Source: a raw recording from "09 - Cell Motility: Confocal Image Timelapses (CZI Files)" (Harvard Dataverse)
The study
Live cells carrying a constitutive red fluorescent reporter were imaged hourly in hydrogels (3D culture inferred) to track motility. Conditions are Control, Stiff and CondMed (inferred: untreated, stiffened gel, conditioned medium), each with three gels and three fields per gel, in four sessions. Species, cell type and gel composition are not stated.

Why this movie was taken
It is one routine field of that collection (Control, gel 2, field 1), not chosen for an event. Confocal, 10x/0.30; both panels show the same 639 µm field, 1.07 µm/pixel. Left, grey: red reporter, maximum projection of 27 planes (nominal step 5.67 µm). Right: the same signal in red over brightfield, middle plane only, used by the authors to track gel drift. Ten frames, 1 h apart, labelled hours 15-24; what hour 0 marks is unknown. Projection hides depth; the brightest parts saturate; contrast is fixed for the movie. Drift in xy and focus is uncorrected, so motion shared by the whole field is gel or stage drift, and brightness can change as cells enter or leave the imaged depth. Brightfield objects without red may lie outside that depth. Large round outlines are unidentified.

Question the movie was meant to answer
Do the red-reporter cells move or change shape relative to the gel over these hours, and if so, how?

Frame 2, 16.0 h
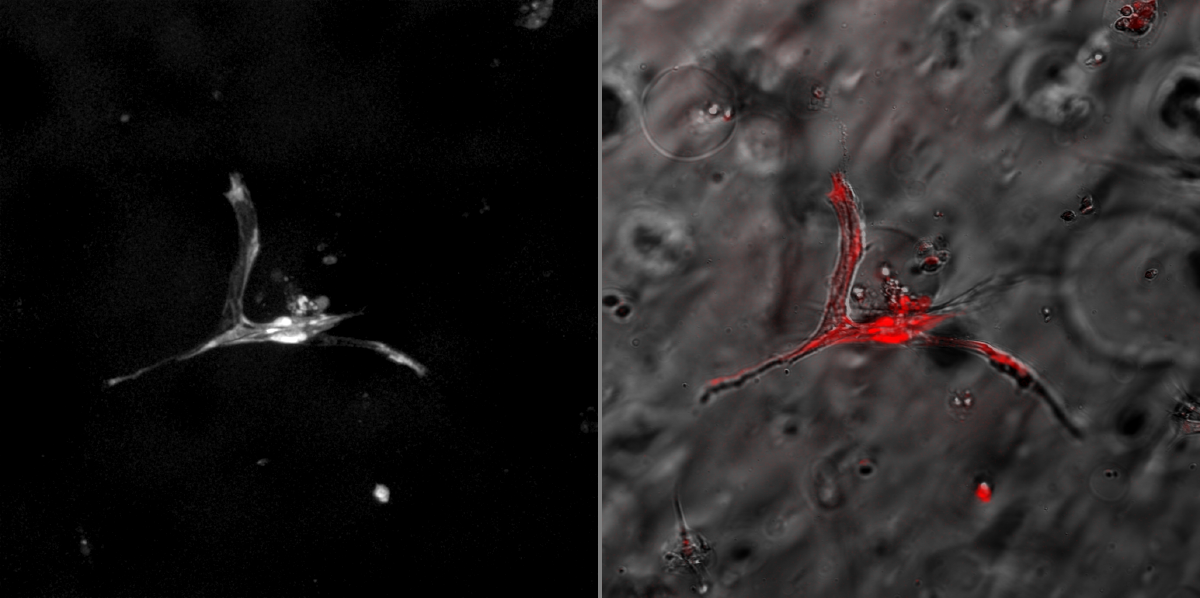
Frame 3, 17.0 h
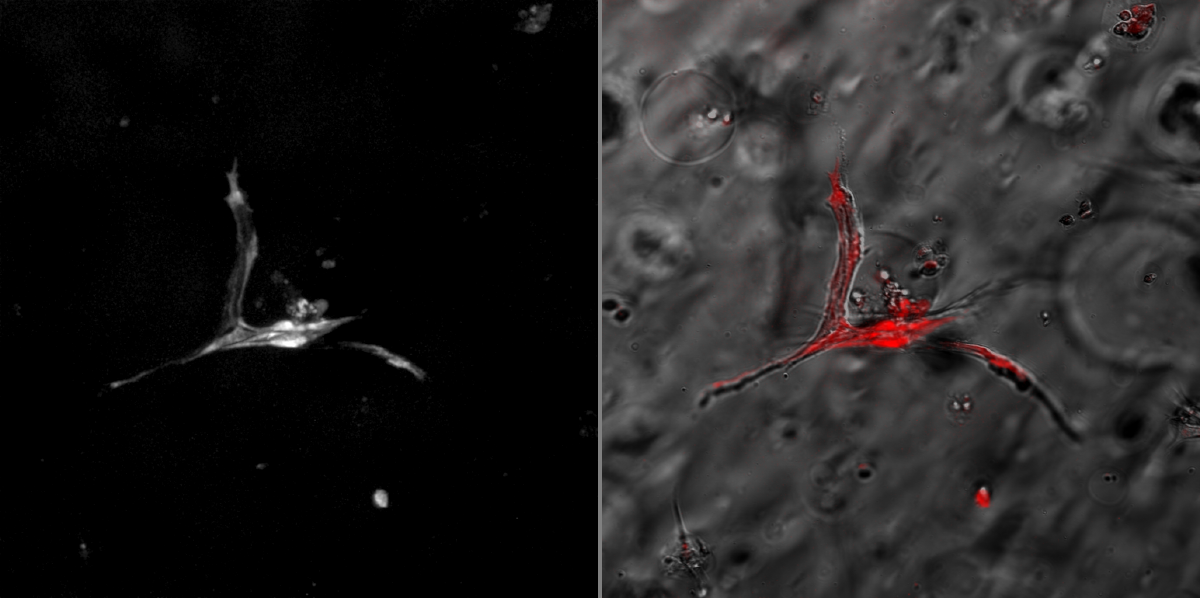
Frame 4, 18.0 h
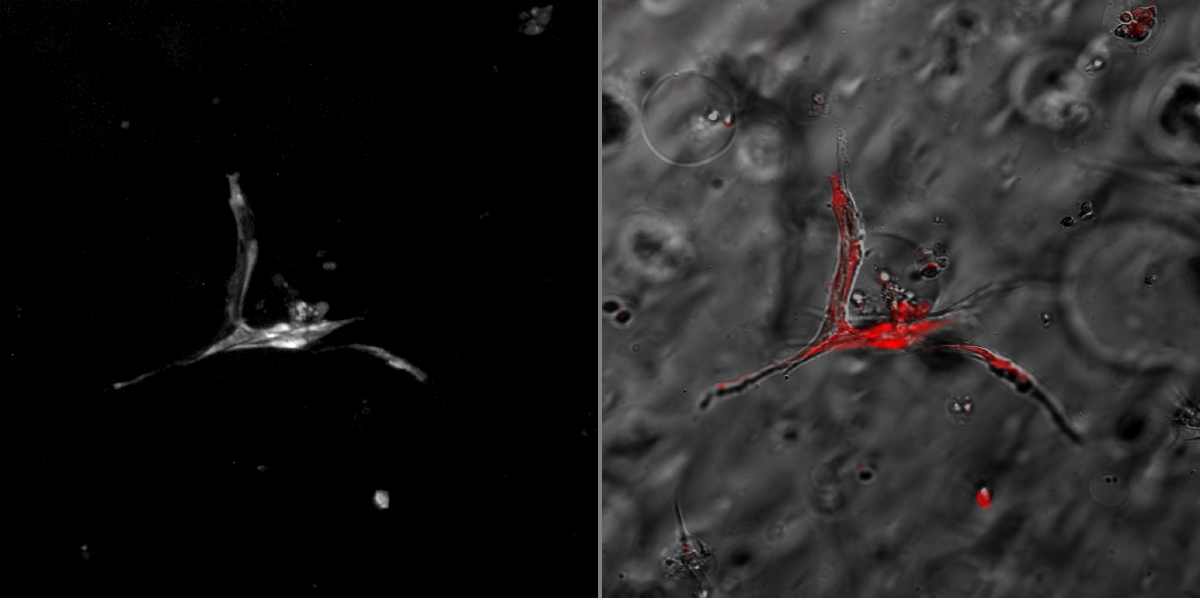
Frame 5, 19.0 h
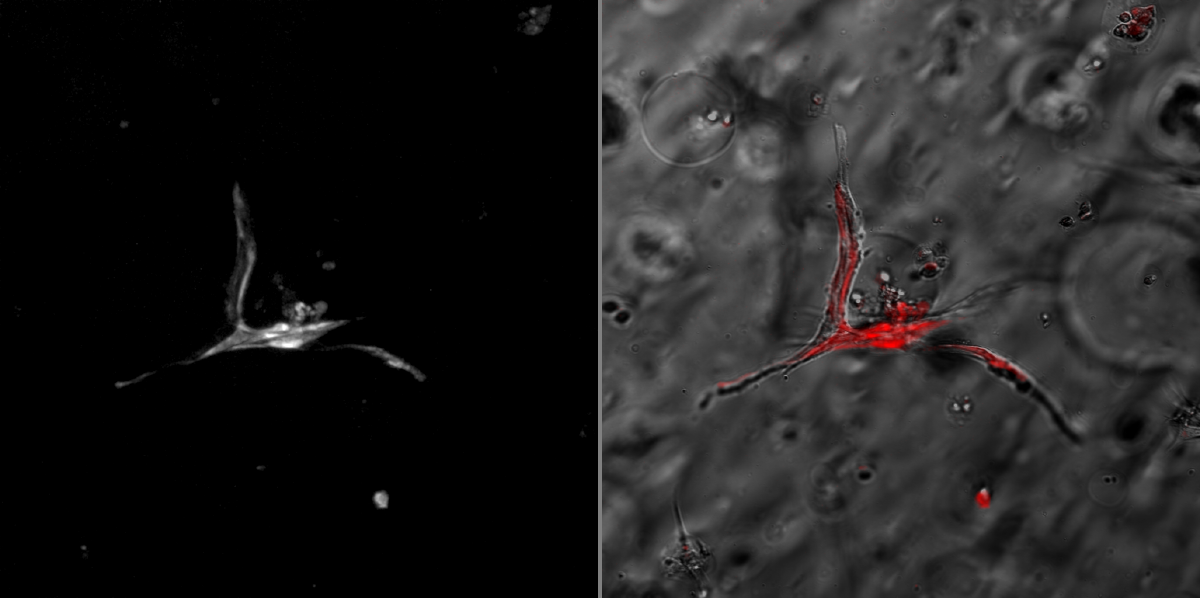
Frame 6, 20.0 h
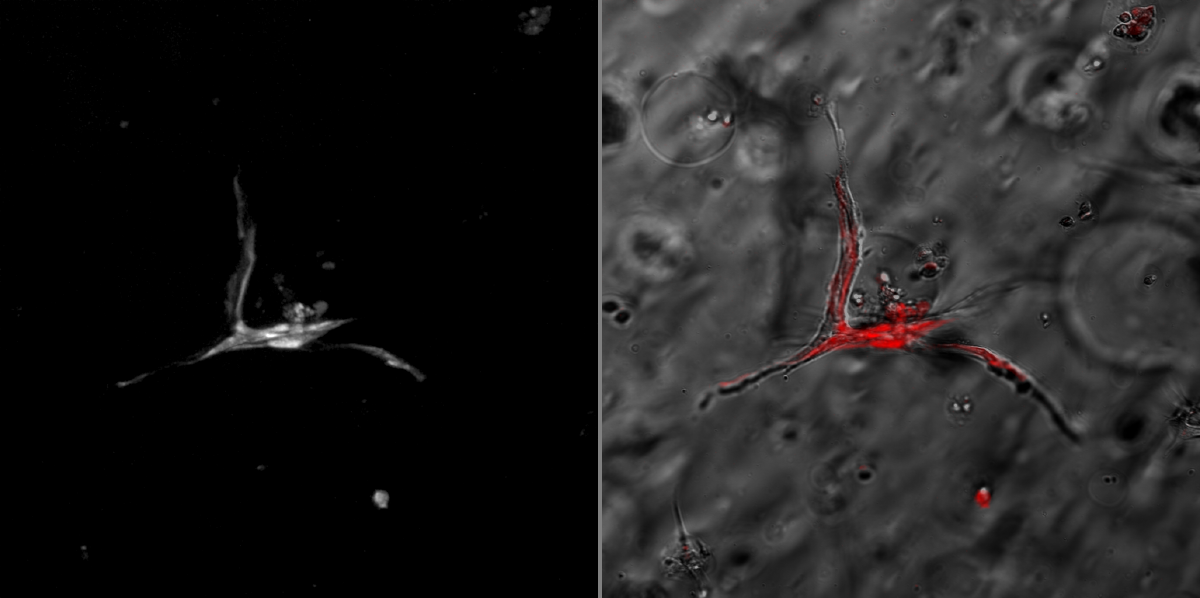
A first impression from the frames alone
A process with little detectable reporter grows outward while the reporter-filled tip behind it retreats, then re-extends. Frames: from 17 to 20 h brightfield shows a thin strand lengthening beyond the reporter tip by about 65 µm in total (notes), while the reporter tip withdraws at 18 and 19 h and tapers outward again at 20 h. Tracking by fluorescence alone would score retraction during net extension. Inference: the process is too thin to hold visible cytoplasm, or cytoplasm moves rearward as membrane advances, or an unlabelled neighbour grows along the labelled arm. Whichever holds, a volume-filling reporter misreads protrusion direction here.

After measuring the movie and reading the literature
A dark process grows past a withdrawing labelled tip
In one brightfield event, a process with no detectable red label grew up to about 25 µm per hour along an older beaded trail and was gone an hour later, while the red label beside it withdrew; whether both belong to one cell cannot be told.

The deciding test, raw reporter planes along the strand or a label for membrane or nuclei, cannot be run here, so the owner of this process is unknown. What is seen is one event in three frames of one movie; 0 of 5 other movies show it whole.

At 18 h a two-edged process about 10 µm wide appears beyond the free end of the labelled arm. Its front lies about 60 µm out at 19 h and 84 µm at 20 h, and it is gone from the brightfield plane at 21 h. The first reader missed that end, and missed an older beaded trail on the same path, whose distal pattern was disturbed (r 0.98 to 0.12) while nearby gel held at 0.99.

The reporter tip withdrew about 25 µm from 17 to 19 h, but half of that is one spike present only at 17 h; from 16 h the net change is about 5 px. Re-extension at 20 h is small. Red sensitivity fell in all six movies, to about half in five, deepest at 20 h in those. After correction, distal red still fell from 134 to 24 between 18 and 20 h while proximal red rose from 104 to 165. Local withdrawal is therefore real; its mechanism is untested.

Could the processing have produced this? A maximum projection would not hide a strand bright in any plane, but black clipping, the sensitivity dip and 8-bit scaling could hide a few per cent of tip-level red; spike-level red would have shown. The projection also makes red at another depth seem to overlie the process. Brightfield is one plane, so leaving that plane could mimic retraction.

For a neighbour (about 45%): the base meets a non-red band on the arm's right edge, which narrows when the process goes, and one clear unlabelled moving cell exists in another gel. Against: red also recedes from the left edge, and the 17 h spike and 20 h thread lie in line with the process. A thin extension of the labelled cell remains about 40%, hidden reporter about 15%.

The claim that the reporter misreads protrusion "whichever holds" fails: if a neighbour owns the process, the reporter reads the labelled cell correctly.

The record is silent and no source paper was found. Nearest opened work, PMC2764386, already shows continual extension and retraction in 3D; PMC6342997 shows cells using another cell's arm as a track. What remains is one unexplained mismatch, a useful caution for tracking rather than a finding.

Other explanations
(a) One labelled cell extends a process too thin in depth to show reporter while its filled cytoplasm moves rearward, about 40%. For: spike and thread in line with the process; distal red falls 134 to 44 as proximal red rises 104 to 170; timing. Against: the process is 10 µm wide and its base meets the non-red band. Proximal gain could also be another labelled cell in the arm, and distal loss a labelled cell retracting.
(b) Reporter at low or moderate level hidden by black clipping, the session-wide sensitivity dip or depth, about 15%. For: the dip is deepest at 20 h in five of six movies' bright signal at about half, and CondMed cells lose red wholesale. Against: spike-level reporter would show.
Image-level checks, separate from ownership: gel drift or focus as the cause of the strand, under 3% (neighbouring gel r=0.97-1.00). Process already present and only entering the single brightfield plane, under 10%: its beads were in focus before and after, and the front advances over three frames; but the process could have left the plane at 21 h rather than retracted.

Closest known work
Nearest opened: PMC2764386 (opened in part). Ocular fibroblasts in 3D collagen continuously retract protrusions while forming new ones, mostly without migrating; confocal time-lapse with phase contrast or DIC in parallel. Same: transient protrusion in 3D. Differs: 10-20 min intervals; passages read report no reporter/brightfield mismatch. Left as new: only the single mismatch event and its path along a beaded trail, with owner unknown.
PMC6342997 (opened in part): cancer cells extend along and migrate on fibroblast protrusions in collagen. Same: one cell using another's arm as a track. Differs: both cell types were known.
PMC5893312 (opened in part): microtubule-dependent branched protrusions in 3D; no label mismatch in passages read.
PMC4229650 (opened in part): telocytes extend long moniliform prolongations, on coated 2D surfaces.
PMC11473597, PMC9786993 (not opened; abstracts): retraction fibres bearing migrasomes behind cells. The beads here are unidentified.
Keyword searches of open papers for reporter-versus-membrane mismatch and re-extension along old trails found nothing closer.

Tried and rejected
Drift or focus as cause of the strand: rejected. Uncorrected red brightness: rejected, since sensitivity falls across all six movies. Threshold effect for spike-level reporter: unlikely by gain-scaled injection; lower levels not excluded. Edge-gap test of the neighbour reading: right gap tracks the process, but left gap widens too, so not decisive; rows 172-190 were unusable because the right-gap rule ran to unrelated background brightness (18-24 px at all hours). Moving tip-box sums jump with spike shape and were not used. Threshold 0.08 and fixed 50-100 lost the distal tip. Tips at 23-24 h unreliable because background rose. The no-red screen also flagged debris, defocus and edge padding, so it only chose crops.

